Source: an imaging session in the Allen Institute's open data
# When the picture stands still, most inhibitory neurons in visual cortex grow more active

A neuron shown an unchanging picture is expected to tire of it. In the upper layers of this mouse's primary visual cortex, most inhibitory neurons did the opposite. Each new grating drew a short burst from them and then pushed them into a trough. If the grating stayed on the screen, two thirds of them climbed for about twenty seconds, while a smaller group faded. The next change reset both groups.

The climb required neither running nor reward, and it seemed to carry the cells part of the way towards the state they took up in front of a blank screen. Yet they never lost track of the picture. Twenty seconds on, they still signalled its orientation without error, and they even told apart gratings of the same orientation.

## The circuit and the experiment

Other work divides cortical inhibitory neurons into a few families. Parvalbumin (PV) cells restrain the output of excitatory neurons. Somatostatin (SST) cells inhibit their dendrites and respond well to large, high-contrast patterns. VIP cells mainly inhibit SST cells, and are inhibited by them in return. Neurogliaform cells, common in layer 1, spread a slow and diffuse inhibition.

Here all the families carried the calcium indicator jGCaMP8s, so no cell's family is known. The recording follows 500 inhibitory cell bodies for an hour in one four-month-old male mouse. They lay in eight planes, each 400 µm across, from 34 to 312 µm deep, which spans roughly layer 1 to the bottom of layer 2/3. Each plane was imaged about 11 times a second. Activity is given as percent change in fluorescence (ΔF/F), and a "point" is one percentage point of that.

The mouse was at the first stage of learning a change-detection task, with its head fixed and free to run on a disc. A stationary grating stayed on the screen and now and then turned abruptly by 90°. A lick within a second of the change earned water, and 11 unscored changes brought it free. A premature lick postponed the change. Later stages of training flash the pictures briefly (Garrett et al. 2020, PMC7043888), but at this stage the screen never goes blank between them. Because the mouse often licked too soon, the 228 changes were followed by gratings lasting from 7 to 83 seconds, with a median of 11. The animal's impatience thus produced an experiment on prolonged viewing.

## 1. A change brings a burst and then a trough

Within half a second of a change, 374 cells (75%) were excited and 55 (11%) were suppressed. The population average peaked 11 points above its previous level at about 0.2 seconds, and by 1.2 seconds it had fallen below that level. Between 2 and 5 seconds, 343 cells were less active than before the change and only 65 were more active. Sham changes, in which the grating stayed the same, brought neither burst nor trough.

The burst probably reflects the surge of excitation that a new image sends through the thalamus and the local excitatory cells. The trough has two sources. One is that the mouse often stopped running to drink. The other is that the change cancelled a slow build-up, described next.

Hardly any cell was indifferent to the screen. Of the 71 cells with no quick response, 59 took part in the build-up. Only one cell in 500 showed no response, no preference among gratings and no slow trend, and that cell followed running. Cells that never lit up may have gone undetected, so this describes the visible population.

## 2. Two thirds of the cells rise as a grating ages

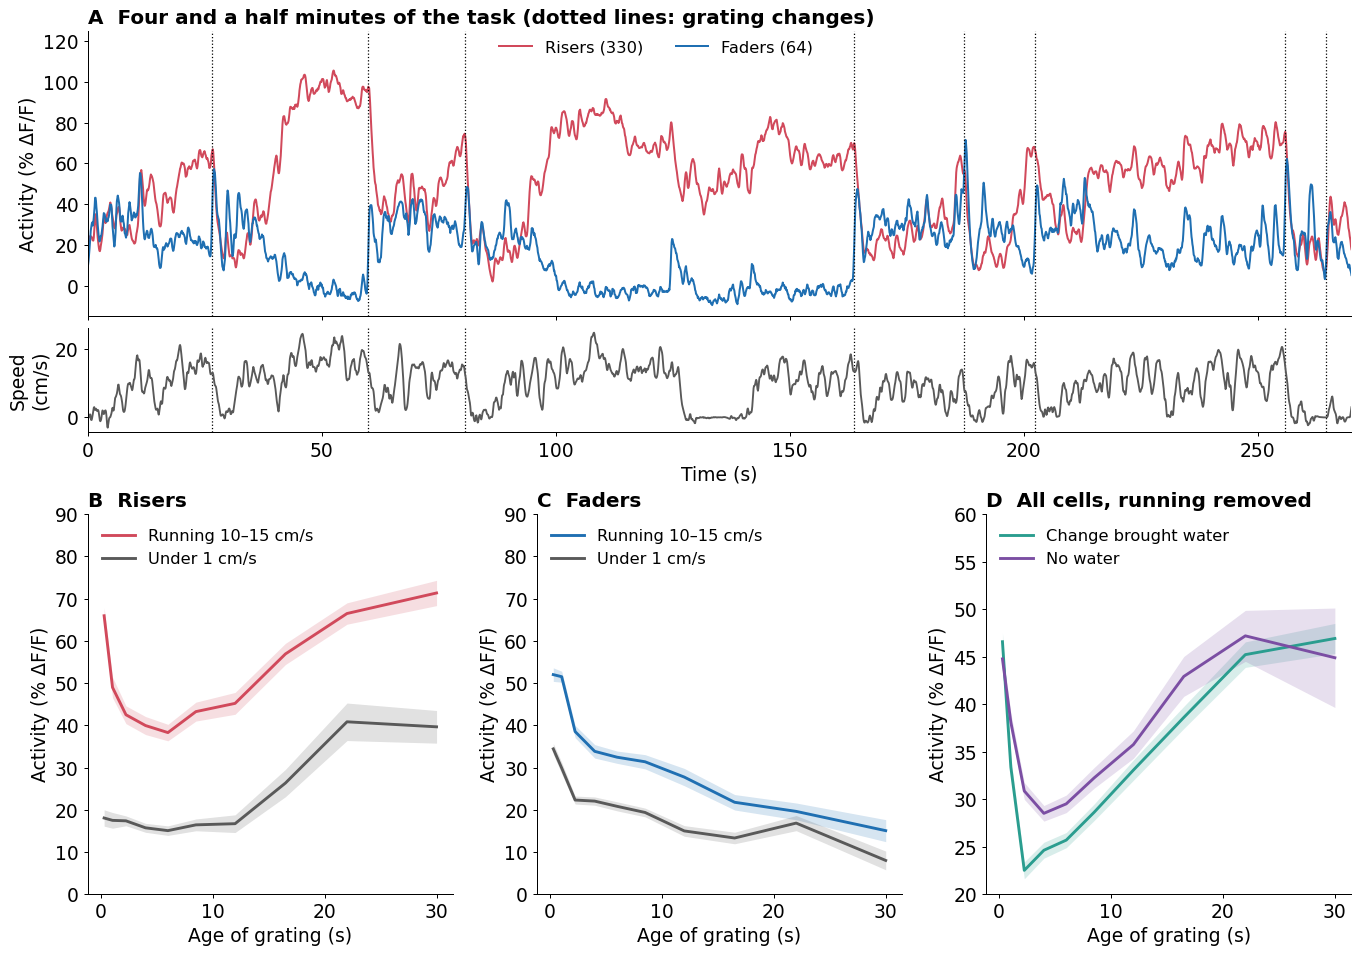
With running, licking and reward allowed for, 330 cells (66%) were more active in front of an old grating, one shown for 16 to 30 seconds, than a fresh one, shown for 3 to 6.5 seconds. I call these cells risers. Another 64 (13%), the faders, were less active. The two names mark the ends of a continuum. The population as a whole gained 13 points (95% interval 10 to 17) and levelled off at about 20 seconds. In the figure, shading is the standard error across gratings.

The effect is plain at a fixed speed (panels B and C). With the mouse running at 10 to 15 cm/s, risers went from 38% ΔF/F at 3 to 7 seconds to 65% at 15 to 35 seconds. Faders went from 34% to 18%. With the mouse nearly still, risers went from 13% to 35%. Panel A includes a stretch in which the mouse stopped altogether, and the risers dipped but stayed well above the faders.

The climb was dependable. Risers gained during 51 of 52 gratings that lasted over 20 seconds, although on a single grating the gain could come as a fairly sudden step. Each cell kept its habit, with slow trends correlating at 0.91 between separate halves of the gratings. The climb appeared for all four gratings, and both early and late in the hour. When change times were shifted at random against the activity, the apparent effect never exceeded 4 points.

Nor was it just a recovery from drinking. The population gained 17 points after changes that brought water and 15 after changes that brought none (panel D), although only 19 unrewarded gratings lasted over 15 seconds. The rise survived without any correction for the glow of surrounding processes, which argues against an artefact of that correction. The faders are less secure, since only 26 stood out in uncorrected fluorescence.

Opposite forms of adaptation are known in this area. During 10 seconds of a high-contrast drifting grating, PV and VIP cells grow more active while most SST cells decline, with time constants of a few seconds (Heintz et al. 2022, PMC8873261). This session shows a similar division during a task, with a motionless stimulus and over a longer span. Among all the inhibitory cells seen, risers outnumbered faders five to one.

## 3. An old grating acts partly like a blank screen

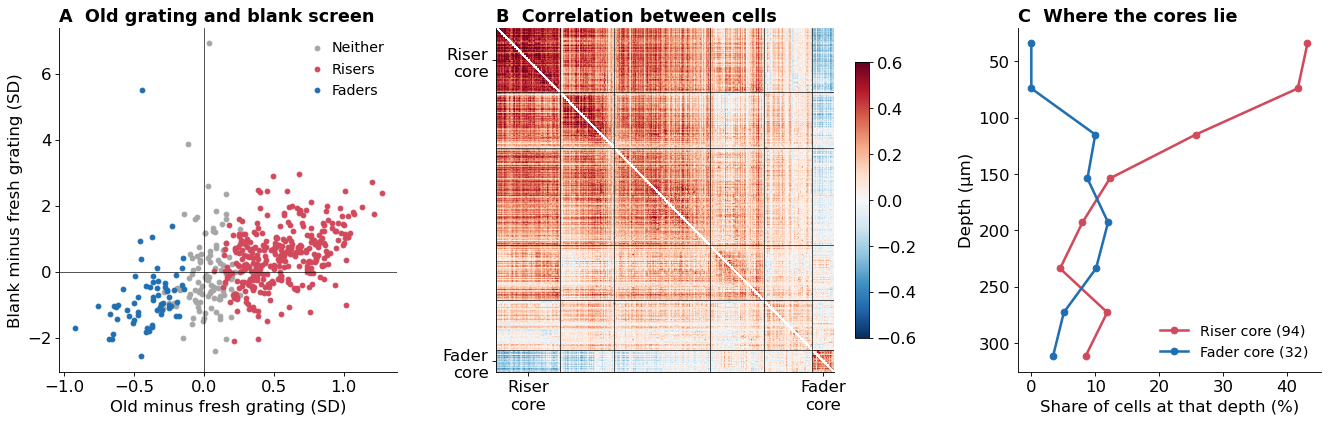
The task began and ended with 20 seconds of no grating, and the mouse ran during both. In the final blank, 73% of risers were more active than during fresh gratings seen at a similar speed, and 88% of faders were less active. Across all cells, the effect of the blank correlated at 0.49 with the effect of a grating's age (panel A), or about 0.4 once each cell's sensitivity to running was discounted. The opening blank gave a similar correlation and again lowered the faders, but the risers, whose baseline fluorescence was still settling, showed no clear gain.

The cells with the largest bursts also tended to fade the most: burst size and slow trend correlated at −0.56. Of the 64 faders, 62 were excited by a change. Of the 55 cells that a change suppressed at once, 47 were risers, and such suppression showed mainly when the change ended an old grating.

One explanation is release from suppression. High-contrast drifting gratings are known to drive SST cells and to push many VIP cells below their resting level (Millman et al. 2020, PMC7591255). If a stationary image loses its force through adaptation, the cells it drives would weaken, and the cells they hold down would recover. The evidence here is only suggestive, because it rests on two short blanks and because the differences between gratings did not fade (section 5).

A rival explanation is that risers signal growing expectation or arousal during the wait. VIP cells do ramp up before expected images in trained mice (Garrett et al. 2020). Against this, the climb was as large while the mouse answered few changes (15 points) as when it answered nearly all (14 points), and riser activity just before a change did not reliably predict a hit. But the mouse licked prematurely during 65 of 68 long gratings, so an old grating nearly always meant an eager mouse. Pupil size was not available, and this explanation remains open.

## 4. A shallow group and a deeper group pull apart

Much of the activity was shared. One common fluctuation held 36% of the variance, and 92% of the cells followed it in the same direction. The average pair of cells correlated at 0.28, or 0.16 after the effects of stimulus and behaviour were removed. Distance hardly mattered: that remaining correlation was 0.17 for pairs 20 to 60 µm apart across the cortical surface and 0.15 for pairs more than 300 µm apart.

Among groups of cells that acted together in the first half of the hour, two stood at opposite extremes (panels B and C above). A riser core of 94 cells, all of them risers, made up 42% of the cells in the two shallowest planes but only 8% below 190 µm. These cells followed running speed (median correlation 0.48), cared little about orientation, and included 35 of the 55 cells suppressed by a change. A fader core of 32 cells, 29 of them faders, was absent from the two shallowest planes. All 32 were excited by changes, 28 preferred one orientation, and their overall correlation with speed was only 0.04.

The groups held together in the second half of the hour, even with stimulus and behaviour discounted. Pairs within the riser core correlated at 0.45, pairs within the fader core at 0.26, and pairs across the two at −0.18. The negative sign depends on subtracting background glow. Without that correction the two cores were simply unrelated (0.02), in a population where most other pairs moved together.

My guess is that the riser core consists largely of VIP and neurogliaform cells, that the fader core is largely SST cells, and that mutual inhibition produces the see-saw. Depth, the response to a blank screen and opposition all fit. But activity alone cannot establish a cell's family or its connections. Faders as a whole were as common near the surface as deeper down. They made up a quarter of the shallowest plane, where SST cell bodies are rare, so fading is unlikely to belong to one family alone.

## 5. The cells distinguish gratings of the same orientation

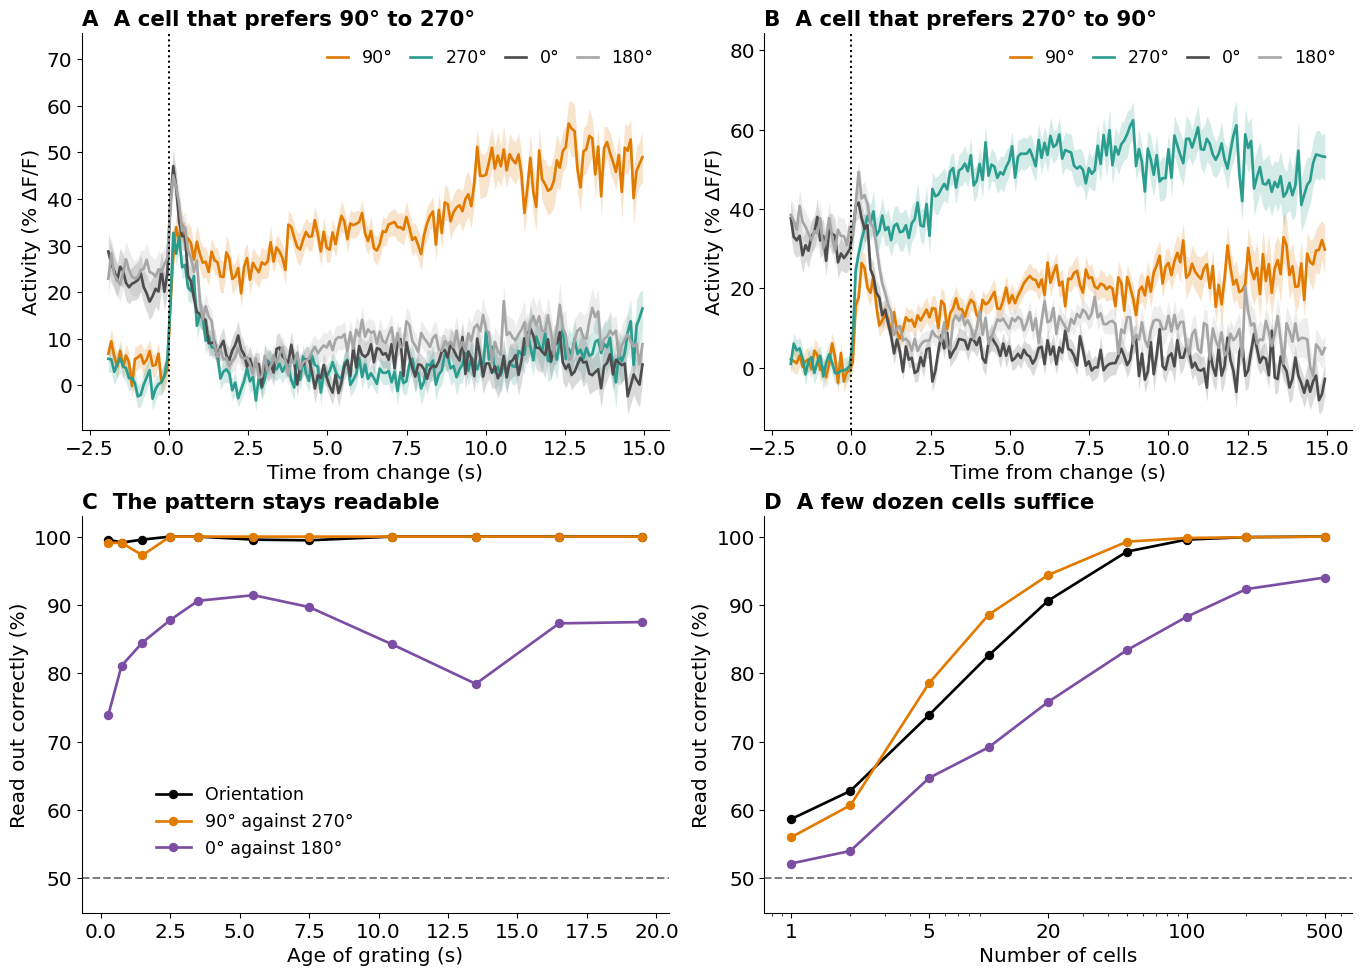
The four gratings were set at 0°, 90°, 180° and 270°. A stationary grating turned through half a circle keeps its orientation, so 90° and 270° should differ only in where the light and dark stripes fall. Inhibitory cells are often described as pooling their neighbours' activity, which ought to blur that difference.

It was not blurred. From 3 to 6.5 seconds after a change, 282 cells (56%) distinguished 90° from 270°, with 170 preferring the first and 112 the second. That is nearly as many as the 328 (66%) that distinguished the two orientations. The two clearest examples (panels A and B) gave a burst to every change and then stayed strongly active for just one grating. Cells with opposite preferences were intermingled, with no detectable clustering, which argues against stray light from the screen as the cause.

Twenty randomly chosen cells gave the orientation of held-out gratings 91% of the time and told 90° from 270° 94% of the time. Fifty cells reached 98% and 99% (panel D). The mouse's running and task outcome gave no clue to the second distinction (51%). With all cells, both readouts were still perfect 19 to 20 seconds after the change, on 56 and 26 gratings respectively (panel C). With running allowed for, the orientation signal was as large for old gratings as for fresh ones, and the difference between 90° and 270° was about a fifth larger. The likeness to a blank screen is therefore only partial: the overall balance shifts while the pattern persists. Probably each cell draws unevenly on inputs that prefer light or dark at particular places, so that stripe position survives the pooling.

The two orientations were not treated alike. Of the orientation-selective cells, 242 preferred the 90°/270° pair and only 86 the other. Just 125 cells (25%) told 0° from 180°, and twenty cells managed 76% on that distinction.

Eye movements offer one explanation. Head-fixed mice move their eyes mainly sideways (Meyer et al. 2020, PMC7284311). If 90° and 270° are the horizontal gratings, as is conventional, sideways movements would leave their stripes in place on the retina and scramble those of the vertical pair. One observation counts against this. Between changes, the cells produced spontaneous bursts at least half the size of the change response about nine times a minute, on average alongside a jerk of the running disc. If these marked stripes jumping across the retina, they should be commoner with one orientation, but they were equally common with both. The asymmetry could instead reflect where the stripe edges happened to fall for this patch of cortex.

## 6. Running sets the overall level, and water adds little

Running was the largest single influence. Average activity was 18% ΔF/F with the mouse nearly still and 49% above 10 cm/s, a step about twice the effect of a grating's age. In all, 431 cells rose with speed and 21 fell. Twenty cells predicted 53% of the variance in speed during held-out stretches, and all 500 predicted 78%. This agrees with reports that locomotion recruits VIP, SST and PV cells alike during visual stimulation (Pakan et al. 2016, PMC5030095), probably through neuromodulation together with stronger local excitation.

Reward was surprisingly ineffective. In an auditory task, reward activates most VIP cells across the cortex, including visual cortex (Szadai et al. 2022, PMC9683790). Here only 6 cells rose in the second after water arrived, and 452 fell. Much of that fall was the visual burst decaying, which could hide a small reward signal: about 320 cells fell at the same moment on misses.

Between 1 and 2.5 seconds after a change, 324 cells had dropped further on hits than on misses and only 9 showed the reverse. But when the mouse was still both before and after the change (24 hits and 33 misses), the population average differed by only about a point, with 26 cells higher on hits and 17 lower. The deep trough after a hit thus mostly accompanies the mouse stopping to drink.

## 7. The mouse's answers changed, and the burst did not

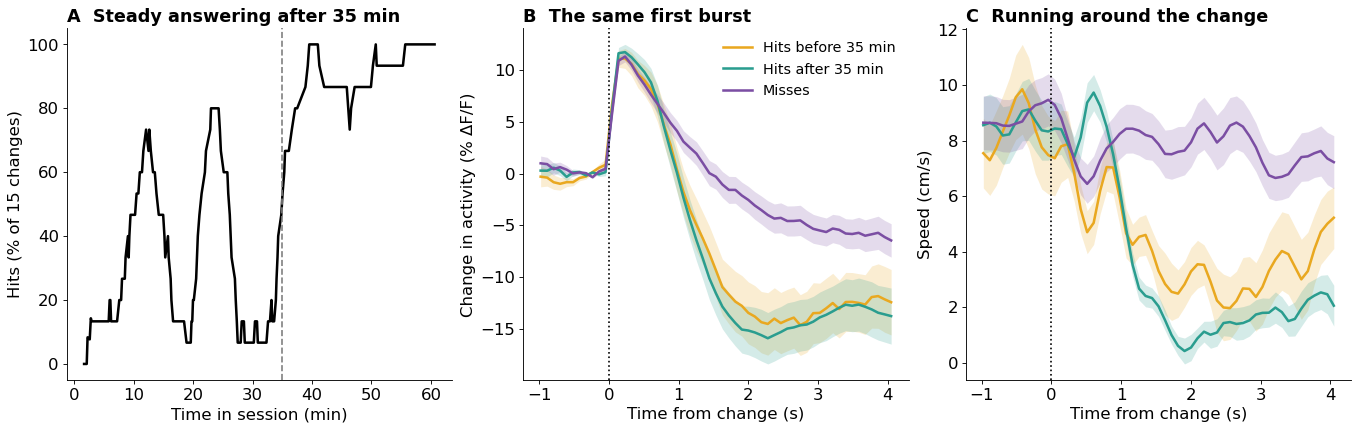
For 35 minutes the mouse worked in fits and starts, answering 36 of 139 scored changes (26%). It then answered 71 of 78 (91%), typically within half a second. Part of that gain was simply more licking, since it also answered 8 of 12 late sham changes. At comparable moments with no change, it licked within a second 17% of the time early on and 45% later. The late performance therefore exceeded guessing, but one session cannot separate learning from renewed motivation.

The inhibitory cells greeted changes in the same way throughout. Over the first 0.3 seconds their burst averaged 9.5 points before the switch and 9.6 after it, and its pattern across cells was nearly identical (correlation 0.96). It averaged 9.8 points on hits and 9.3 on misses, a difference within the noise. With running and timing allowed for, no single cell reliably separated the two at that stage. Ten cells could tell a change from an uneventful moment 88% of the time. The whole population flagged 106 of the 110 changes that the mouse missed.

The mouse's legs registered the misses too. On 54 missed changes during running, it slowed from 16 to 11 cm/s within about half a second and then picked up again. Its failures were evidently not failures of the signal to reach visual cortex. What changed at 35 minutes probably lay in the circuits that turn that signal into a lick, although excitatory cells in this same area were not observed.

## What this suggests

In this one mouse, the inhibitory network carried several things at once: a brief notice that the picture had changed, a steady description of the picture, a level set by running, and a slow build-up that followed either the age of the picture or the wait for the next one. If the guessed identities are right, an ageing scene shifts inhibition away from SST cells and towards VIP, neurogliaform and perhaps PV cells. That would move the circuit towards the state thought to favour weak inputs, and each new image would reverse the shift. Molecular identification of the two cores, together with measurement of the eyes, would test this reading.

